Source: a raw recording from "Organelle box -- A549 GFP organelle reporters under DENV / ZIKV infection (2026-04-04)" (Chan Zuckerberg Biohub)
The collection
Live A549 human lung adenocarcinoma cells, each well carrying one GFP-tagged organelle marker, were imaged in 3D on a spinning-disk confocal under three conditions: uninfected, Dengue virus and Zika virus. For this marker there is one well per condition, with several fields in each. Fields of one well may overlap and are not independent replicates.

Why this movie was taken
It is one uninfected control field (well A1), for comparison with infected fields. Nobody selected it for what it shows. Left panel: GFP-tagged LAMP1, a lysosome marker, as a maximum projection that may not span the full cell depth, reduced in size and shown at gamma 0.7 with fixed contrast; the brightest parts can saturate. Right panel: label-free phase of the same field, one plane, reconstructed from brightfield. Scale 0.352 µm per pixel. There are only 5 frames, at 0, 6, 12, 18 and 24 h after the first frame, so cells can move, divide or detach unseen between frames. No virus was added to this well. Bleaching, drift and focus are not corrected. Predicted nucleus and membrane channels are not shown.

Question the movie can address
In uninfected cells, do the LAMP1 signal's brightness and distribution, and the cells' number, shape and coverage, change or stay the same over 24 h?

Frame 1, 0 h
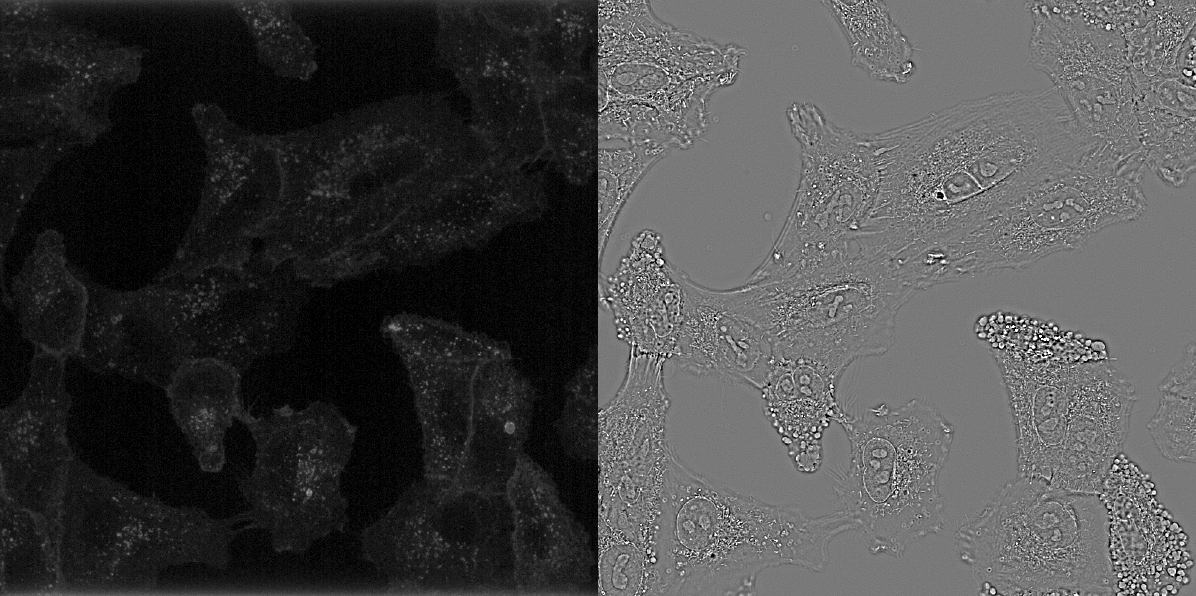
These A549 cells are an epithelial line derived from human lung adenocarcinoma, and their lysosomes form a mobile degradative and nutrient-sensing system. LAMP1 is a heavily glycosylated protein of the late endosome and lysosome membrane. It reaches them from the Golgi, largely by way of the plasma membrane (PMC13193097), and motors then carry the organelles along microtubules between the cell centre and periphery. This uninfected well supplies the baseline: how much lysosomes and cells change in 24 h without Dengue or Zika virus.

At the start the cells form loose, subconfluent islands with bare substrate between them, about a third of the field, and most are spread flat and adherent with intact nuclei. Their lysosomes are many small, separate puncta, densest beside the nucleus in some cells and dispersed toward the edges in others. LAMP1 also faintly outlines cell borders, which fits a surface pool, perhaps enlarged by expression of the tagged protein. One cell holds a rounded, bright-rimmed LAMP1 body nearly 4 µm across, probably a swollen endolysosome or autolysosome.

A few cells are covered in spherical protrusions in phase. LAMP1 traces the scalloped outer margin of these cells only faintly, as it does other cell borders, so the spheres are more likely plasma membrane blebs than swollen lysosomes. One such cell is slim, lies along the free edge of a pair of flat cells, and has its own LAMP1 border and puncta. Whether the blebs mark motility, stress or early death cannot be judged from one frame, but such cells exist here without virus.

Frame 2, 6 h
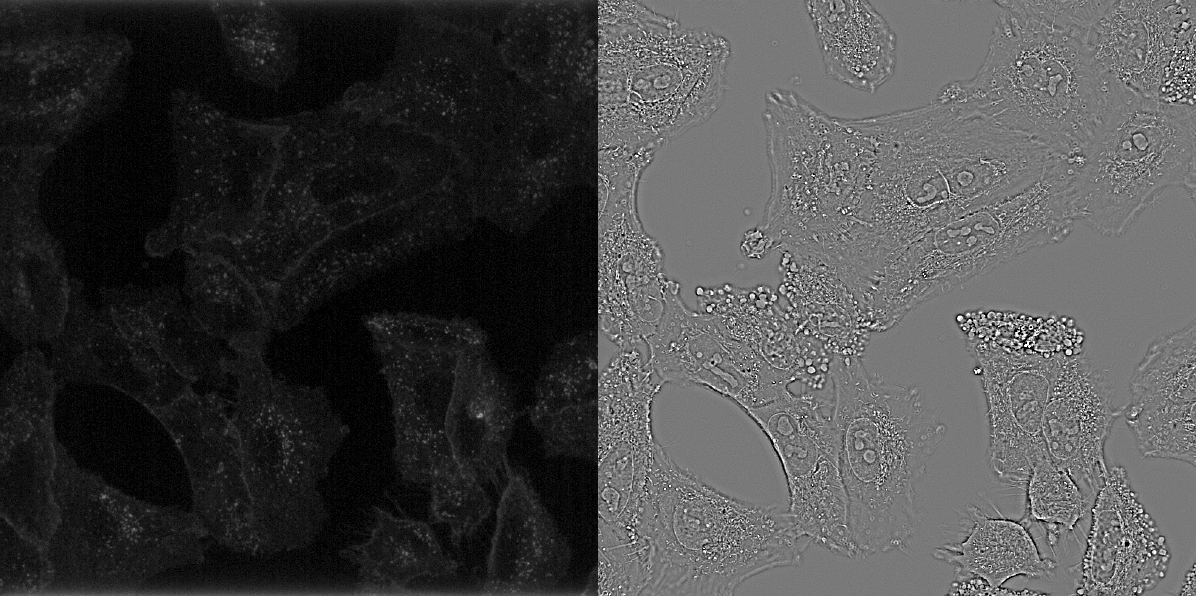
The islands are rearranging by migration and spreading, while the lysosomes keep their dispersed, punctate organisation. Neighbouring islands have joined up and now enclose an oval patch of bare substrate. Its smooth, concave edge suggests tension along the cell margins, probably from actomyosin.

Blebbing has shifted between sites. The two blebbing cells that flanked this gap at 0 h are no longer recognisable there, and two cells heavily covered in spheres, at least one with its own LAMP1 outline, now sit on the neighbouring edge of the central island. They may be the same cells, moved, or new blebbers; 6 h gaps cannot tell.

Below the paired flat cells, one large flat cell has given way to two small ones with thin retraction fibres. They are probably daughters respreading after an unseen division, although migration with partial detachment could look similar. LAMP1 puncta are present in both.

The swollen LAMP1 body is gone; the cell in its place has a smaller, compact bright cluster beside the nucleus. Fission or tubulation of the endolysosome could do this, as could its loss from the imaged depth. The slightly dimmer signal could be bleaching or focus.

The slim cell along the pair's free edge keeps its spheres and its LAMP1 puncta, and the flat cells beneath stay spread with intact nuclei. Six hours of persistence argues against rapid apoptosis there.

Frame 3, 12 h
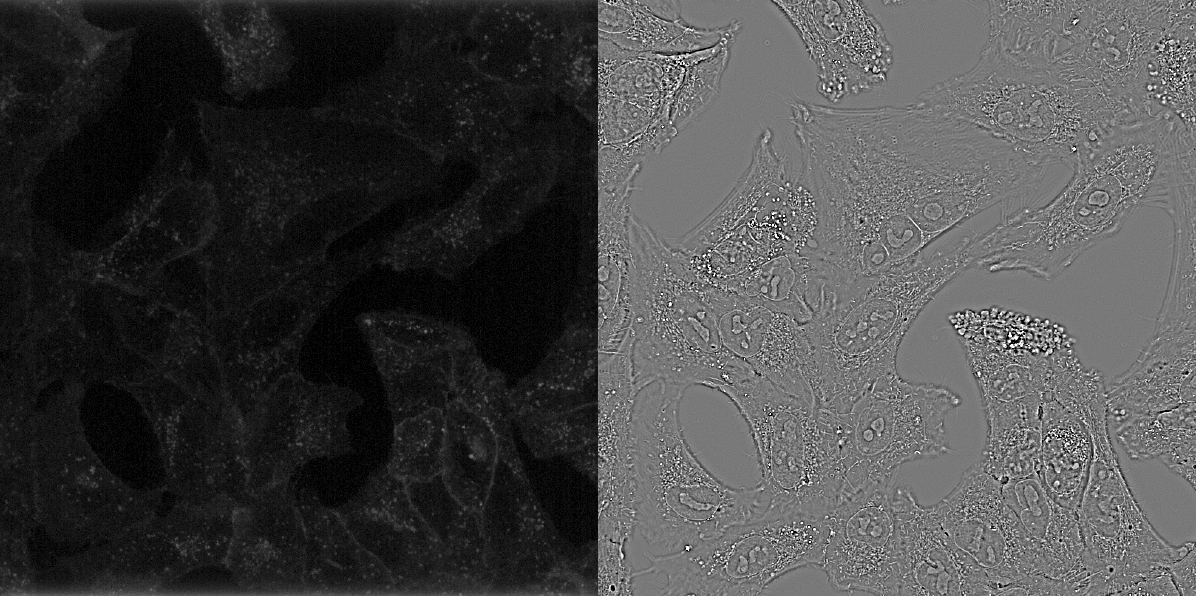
The cells keep moving and filling in the islands. Those around the bare patch have advanced into it, shrinking it to about half its area while the margin stays smooth, and spread, nucleated cells now occupy the area below the paired cells. The two small cells seen there at 6 h can no longer be told apart from these neighbours. They may have respread, with division or immigration adding cells, which 6 h gaps cannot separate.

Lysosomes remain small, separate puncta. The cell facing the free space beside the patch holds nearly all of them on the free-edge side of its nucleus, as it did at 0 h and, less strictly, at 6 h. Its lysosome polarity has therefore been kept or restored, probably by microtubule transport, rather than newly set up. LAMP1 per cell area is only slightly lower than at 6 h, too small a change to read as lysosome loss.

Most spheres along the central island's edge are gone and flat, nucleated cells lie there. This fits reversible blebbing, although a neighbouring granular cell still carries spheres. The slim blebbing cell on the pair's free edge persists, and an oval, nucleus-like outline is now visible inside it.

The large flat cell with two pressed-together nuclei now shows a third, smaller nuclear profile beside them. No LAMP1 border separates the three, so it is probably one multinucleate cell.

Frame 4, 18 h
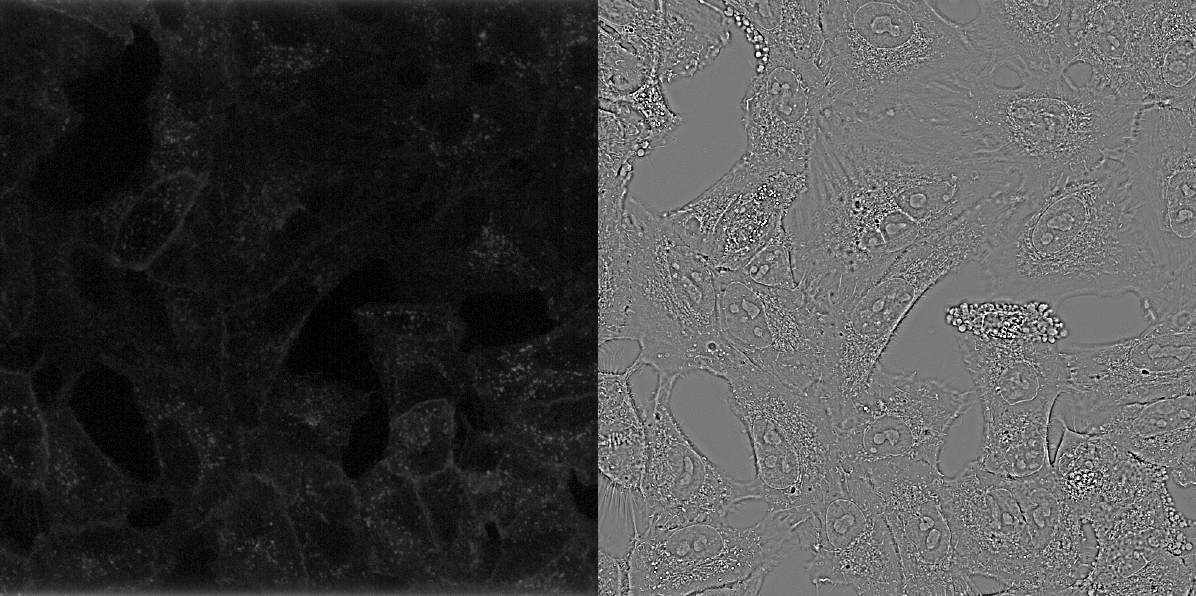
The islands are merging into a nearly continuous sheet, and bare substrate has roughly halved since 12 h, to about a tenth of the field. Spread, nucleated cells now occupy most of the formerly open areas, and the large gap around the slim blebbing cell is reduced to smaller pockets. Migration and flattening contribute, but somewhat more nuclei are visible than at 12 h, so unseen division or immigration probably does too; no mitotic figure is visible. Closure is uneven: the oval patch did not shrink this time, and small gaps opened near it and beside the paired cells, suggesting that tension and cell movement also pull neighbours apart.

Lysosomes stay small and separate, with no general swelling or collapse. A compact cell below the pair, sharply outlined by LAMP1, gathers its puncta near one end. Its narrow, granular neighbour has probably shifted and rounded, since a granular cell with a nucleus and a hazy LAMP1 patch now lies just beyond it. The multinucleate flat cell has gained dark spheres beside its nuclei.

The slim blebbing cell is little changed in length, just over 40 µm. LAMP1 puncta line its outer edge, a nucleus-like outline remains inside it, and the flat cell beneath has an intact nucleus. New beads along margins of the remaining open gap probably reflect renewed blebbing or retraction.

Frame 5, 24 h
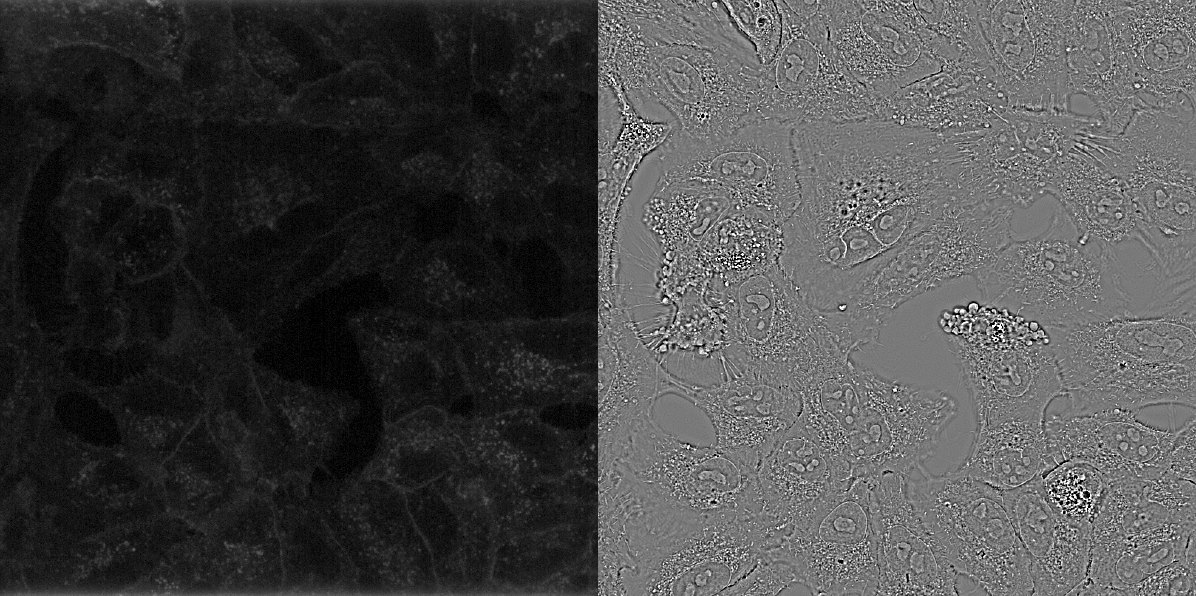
The sheet keeps closing by spreading and migration, leaving about a twentieth of the field bare, but local retraction still reopens it. Flat, nucleated cells have advanced into the last large gap, leaving a narrow crescent, and they have covered the space beside the slim blebbing cell. The oval patch has shrunk to little over a third of its 18 h area, whereas the two central pockets, linked by only a narrow neck at 18 h, now form one channel as neighbouring margins withdraw. Along the crescent, cells have pulled in, with blebs and fine retraction fibres, probably through actomyosin contraction; early death remains possible for the most beaded ones.

Lysosomes stay as small puncta, often clustered near nuclei, and LAMP1 still traces many borders. The two pools diverge: the brightest puncta stand out less than at 18 h, while the diffuse LAMP1 signal across the cells is somewhat higher. Denser, perhaps thicker cells and softer focus could produce both, so this is not evidence of lysosome loss. The dark spheres beside the multinucleate cell's nuclei are spread more widely than at 18 h and have no clear LAMP1 rims, so their identity is uncertain.

The slim blebbing cell is still in place after 24 h, with fainter LAMP1 puncta, and the flat cell beneath keeps its nucleus. This uninfected baseline thus includes fading puncta, rearrangement and blebbing without virus.

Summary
A549 cells attach, spread and migrate, while their lysosomes move along microtubules and LAMP1 marks their membranes plus a faint surface pool. At 0 h the cells formed loose islands with dispersed LAMP1 puncta. By 6 h islands had joined around a smooth-edged oval gap, blebbing cells sat on the central island's edge, and two small cells, probably daughters of an unseen division, lay where one large cell had been. At 12 h the gap had about halved and most of those blebs had gone; one edge cell held its puncta on its free side, as it had at 0 h. By 18 h spread cells formed a nearly continuous sheet. By 24 h only a crescent, a channel and small pockets remained, while local retraction and blebbing continued. Nuclei visible in the field rose from about two dozen to about forty, so division or immigration contributed alongside spreading. Lysosomes stayed small and separate throughout, though the brightest puncta faded. No mitotic figure was clearly caught.

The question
The movie answers this partly. Coverage clearly rises: bare substrate falls from about a third of the field at 0 h to about a tenth at 18 h and a twentieth at 24 h. Cell number in the field also rises, but 6 h gaps cannot separate division from immigration. Shapes change from island-edge cells, some blebbing, to mostly flat, packed cells. LAMP1 stays punctate, with shifts within cells and no field-wide swelling or collapse. At fixed contrast, LAMP1 signal per cell area falls by about a quarter from 0 to 18 h, then partly recovers by 24 h, while the brightest puncta fade by over a third across the movie. In one other uninfected field of this well the signal per cell area rose over the same 24 h, so dimming is not a uniform property of uninfected cells or simply of equal bleaching. Focus, bleaching and cell thickness cannot be separated here, so lysosome content remains unanswered. One field cannot represent all uninfected cells.

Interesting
1. The large flat central cell appears multinucleate. Two nuclei meet at a sharp phase line from 0 h, a third, smaller profile is visible at 12–24 h, and no LAMP1 border divides them. It gains dark perinuclear spheres by 18 h, more widespread at 24 h. It could be a polyploid cell storing lipid or forming vacuoles. Confidence is moderate for multinucleation, low for the spheres' identity. Test with DNA, membrane and neutral-lipid dyes.

2. The dense cap on the paired cells is probably a separate, slim blebbing cell, about 40 µm long, lying along their free edge from 0 to 24 h. It has its own LAMP1 outline and puncta, and a nucleus-like outline at 12 and 18 h. It could be a poorly spread, stressed or slowly dying cell, or one blebbing chronically. Persistence is certain, separateness is likely, mechanism unknown. Test with a DNA dye, minute-scale imaging, annexin V and myosin inhibition.

3. Compact cells outlined by LAMP1 sit below the paired cells at 12 and 18 h. One is granular, with a nucleus and a hazy LAMP1 patch, and a round body full of dark and bright granules lies in nearly the same place at 24 h. They could be overlying, vacuolating, dying or engulfed cells. Confidence is low, and continuity is likely but unproven. Test with 3D membrane imaging and a caspase reporter.

